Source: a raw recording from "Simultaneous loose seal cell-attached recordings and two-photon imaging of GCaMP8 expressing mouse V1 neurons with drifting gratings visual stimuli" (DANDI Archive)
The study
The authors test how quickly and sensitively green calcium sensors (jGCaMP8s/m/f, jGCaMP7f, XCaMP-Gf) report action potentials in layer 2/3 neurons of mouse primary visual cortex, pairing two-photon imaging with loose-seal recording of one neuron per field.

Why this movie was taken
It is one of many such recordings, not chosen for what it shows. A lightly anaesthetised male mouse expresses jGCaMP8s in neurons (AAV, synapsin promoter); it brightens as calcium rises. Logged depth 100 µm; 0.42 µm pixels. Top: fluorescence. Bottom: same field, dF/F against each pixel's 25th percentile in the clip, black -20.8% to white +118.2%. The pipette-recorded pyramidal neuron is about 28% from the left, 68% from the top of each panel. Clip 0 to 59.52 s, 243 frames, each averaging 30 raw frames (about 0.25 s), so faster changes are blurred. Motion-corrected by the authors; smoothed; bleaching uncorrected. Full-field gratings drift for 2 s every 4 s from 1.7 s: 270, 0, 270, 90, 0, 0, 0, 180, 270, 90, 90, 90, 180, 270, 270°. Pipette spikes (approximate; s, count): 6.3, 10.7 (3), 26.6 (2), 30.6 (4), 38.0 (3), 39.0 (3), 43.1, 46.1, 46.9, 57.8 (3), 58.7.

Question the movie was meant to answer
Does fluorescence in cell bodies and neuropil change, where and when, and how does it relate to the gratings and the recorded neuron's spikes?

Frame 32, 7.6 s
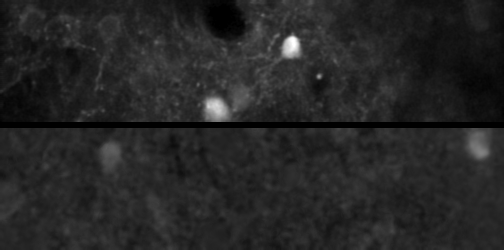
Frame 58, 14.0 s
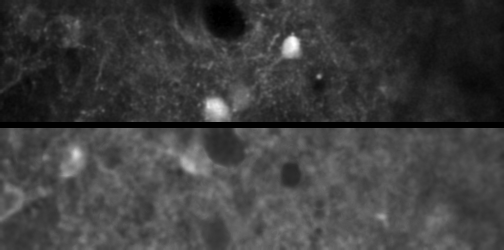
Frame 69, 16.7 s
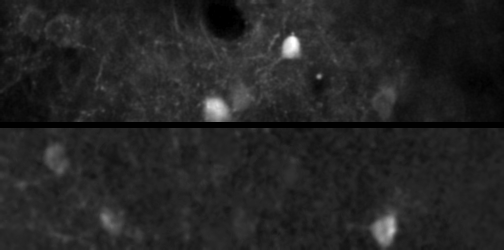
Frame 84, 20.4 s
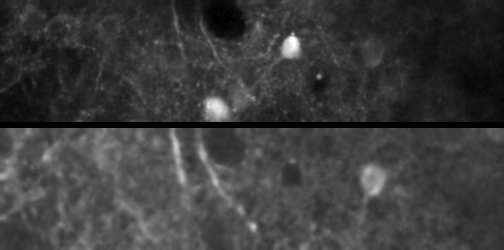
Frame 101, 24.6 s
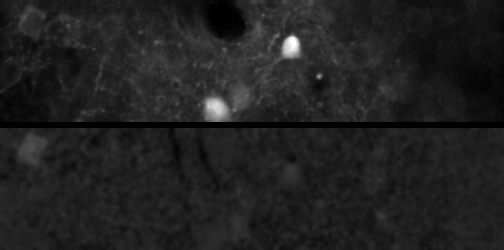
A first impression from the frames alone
Out-of-stimulus waves cluster shortly before the next grating, as if the slow rhythm is partly entrained to the 4 s cycle. Seen: waves called spontaneous begin at about 5.2, 9.1, 13.0 and 57.1 s, or 0.5-0.7 s before the next grating; another begins at 48.7 s, about 1 s before. The first three are about 3.9 s apart, close to the stimulus period. A slight rise at 29.0 s and two somata relighting at 33.4 s fall in the same late part of the cycle. Inference: these may be delayed post-offset rebounds (about 1.0-1.5 s after offset), entrainment of a slow anaesthetic oscillation, or anticipation learned from the fixed interval. Counter-cases: the wave at 19.9 s starts just after offset, and the neuropil is quiet or in a trough before the gratings at 25.7, 41.7, 45.7 and 53.7 s. An intrinsic rhythm near 4 s could coincide by chance. It matters because such waves contaminate onset-aligned averages.

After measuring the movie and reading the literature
Between-grating brain waves show no proven stimulus clock
Waves of calcium activity in an anaesthetised mouse's visual cortex sometimes start shortly before the next moving pattern, but in six recordings this is mostly explained by waves needing time to recover after the previous one, with a small late excess that the fixed timing cannot explain or assign to a brain clock.

The test this claim most needs, gratings omitted or jittered, cannot be run on a fixed 2 s on, 2 s off cycle. So entrainment, rebound after offset and anticipation cannot be told apart here.

The waves themselves are real. Those named reach half-rise at 4.89, 9.04, 12.91, 48.69 and 57.08 s, 0.6-1.0 s before the next grating, with somata and dendrites lighting too. Averaging over 0.25 s could shift these times by about 0.12 s but not produce them. Other gratings in the movie evoke half-rises about 0.2 s after onset, so the clock is sound.

Clustering before the grating is less clear. A single threshold finds 15 gap onsets, spread from 2.1 to 3.7 s after grating onset; a uniform spread is not rejected (p=0.48), and just 3 of 15 gaps have one 0.4-0.8 s before the grating. The "33.4 s" event reaches half-rise in the neuropil only after the grating begins.

All five other movies have gap waves, but none has a clear average rise at 3.0-3.5 s, and one of the five shows a non-uniform gap phase. What repeats in six of six is the rise in the first half second of the grating.

My first tests ignored how many frames were still free to start a wave. Correcting this helped the first reader: pooled over six movies, onset probability rises late in the gap (p=0.007; 0.001 at a higher threshold). Most of it follows time since the previous wave: 3 onsets in 148 frames in the first 0.4 s, 11 in 36 frames beyond 2 s, although my detector adds some of that dead time. A smaller effect of phase remains (p=0.029 and 0.011), without reaching significance in this movie (0.075, 0.18) or in the other five (0.089, 0.065).

I therefore favour spontaneous anaesthetic waves limited by recovery, at about 0.6. Recovery is seen in timing; its mechanism is inferred. Refractory, interchangeable evoked and spontaneous calcium waves are described in isoflurane-anaesthetised rats (PMC5658067), and late rebound in awake mouse V1 (PMC4537103). Only the weak late excess would be new.

The caution about baselines holds in this movie: after a rising gap wave the further rise was 3.4 points, against 20.4 otherwise, partly by arithmetic because the baseline enters both. The paper's population pipeline uses the 0.7 s before the stimulus as baseline; an effect on its results is untested.

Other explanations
Post-offset rebound or release from suppression (about 0.25). For: residual late phase effect pooled; modal bin 1.0-1.25 s after offset, 21 of 71. Against: not significant within this movie (p=0.075, 0.18) or within the other five (p=0.089, 0.065); movie 120 falls through this time (z -3.1). Not separable from the next rival with a fixed 2 s gap.
Entrainment of an intrinsic slow rhythm (about 0.1). For: three waves about 4 s apart, and the same residual effect. Against: the run ends after three; 3 of 15 gaps have an onset 0.4-0.8 s before the grating. Omitted or jittered gratings are the needed test and cannot be run here.
Learned anticipation (about 0.03). Against: no mean ramp in any of six movies; sedated animal. Same missing test.
Timing error (about 0.01). Against: half-rises at other gratings in this movie come about 0.2 s after onset; 7-14 onsets per movie fall at 0-0.5 s; stimuli were synchronised to frame-start pulses.
Screen light, focus or laser artefact (about 0.01). Against: localised somata and dendrites light; grey mean-luminance blank. For: vessel pixels follow the neuropil (r=0.88) by about 14 raw units v 102 in the dim right region, and bright somata also co-vary (r=0.58, 0.82), compatible with scatter.

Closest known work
Nearest opened: PMC5658067 (passages). Same: under isoflurane, sensory-evoked calcium waves are indistinguishable from spontaneous ones and later pulses in a train evoke none, read as refractory. Differs: rats, fibre photometry, forepaw stimulation; no phase analysis against a 4 s visual cycle seen. Left as new: only the weak late-gap excess in mouse V1, cause unknown.
PMC4537103 (passages): late rebound depolarisation in mouse V1, peak about 0.4-2.0 s after a flash. Same: delayed activity that can mix with the next grating. Differs: awake mice, flashes.
Not opened, abstract openings only: PMC5747522, pigeon visual thalamus retaining an entrained oscillation; PMC3504086, evoked bursts in mouse visual cortex under isoflurane; PMC7728401, separating spontaneous from evoked calcium activity.

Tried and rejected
Rejected as causes of the waves: timing error, screen light, focus or laser change. Not found: pre-grating ramp.
Superseded: my KS and lag-shuffle tests ignore time at risk; checks replace them and moved me toward the finding. Positive control: evoked bin z 2.7-6.3 in six of six movies. Simulated 30% clustering is detected with power 0.79 at n=71, only if all movies share a phase.
Not used as evidence: correlation of onset with previous fall (rho 0.46; inflated because onset must follow fall); pre-level v later rise (r=-0.83; shares the baseline).
Limits: p values uncorrected, thresholds overlap, events within a movie treated as independent. Each displayed frame averages 30 raw frames (about 0.25 s) and is labelled at its start, as I understand it, so leads could be about 0.12 s shorter; this cannot create 0.6-1.0 s leads but blurs phase. The movie is one imaging plane, so projection is not involved. It is a 60 s excerpt of a longer session; 15 gaps may mislead, and the excerpt alone could make a chance three-wave run look rhythmic. Full-rate and full-length data were not available.

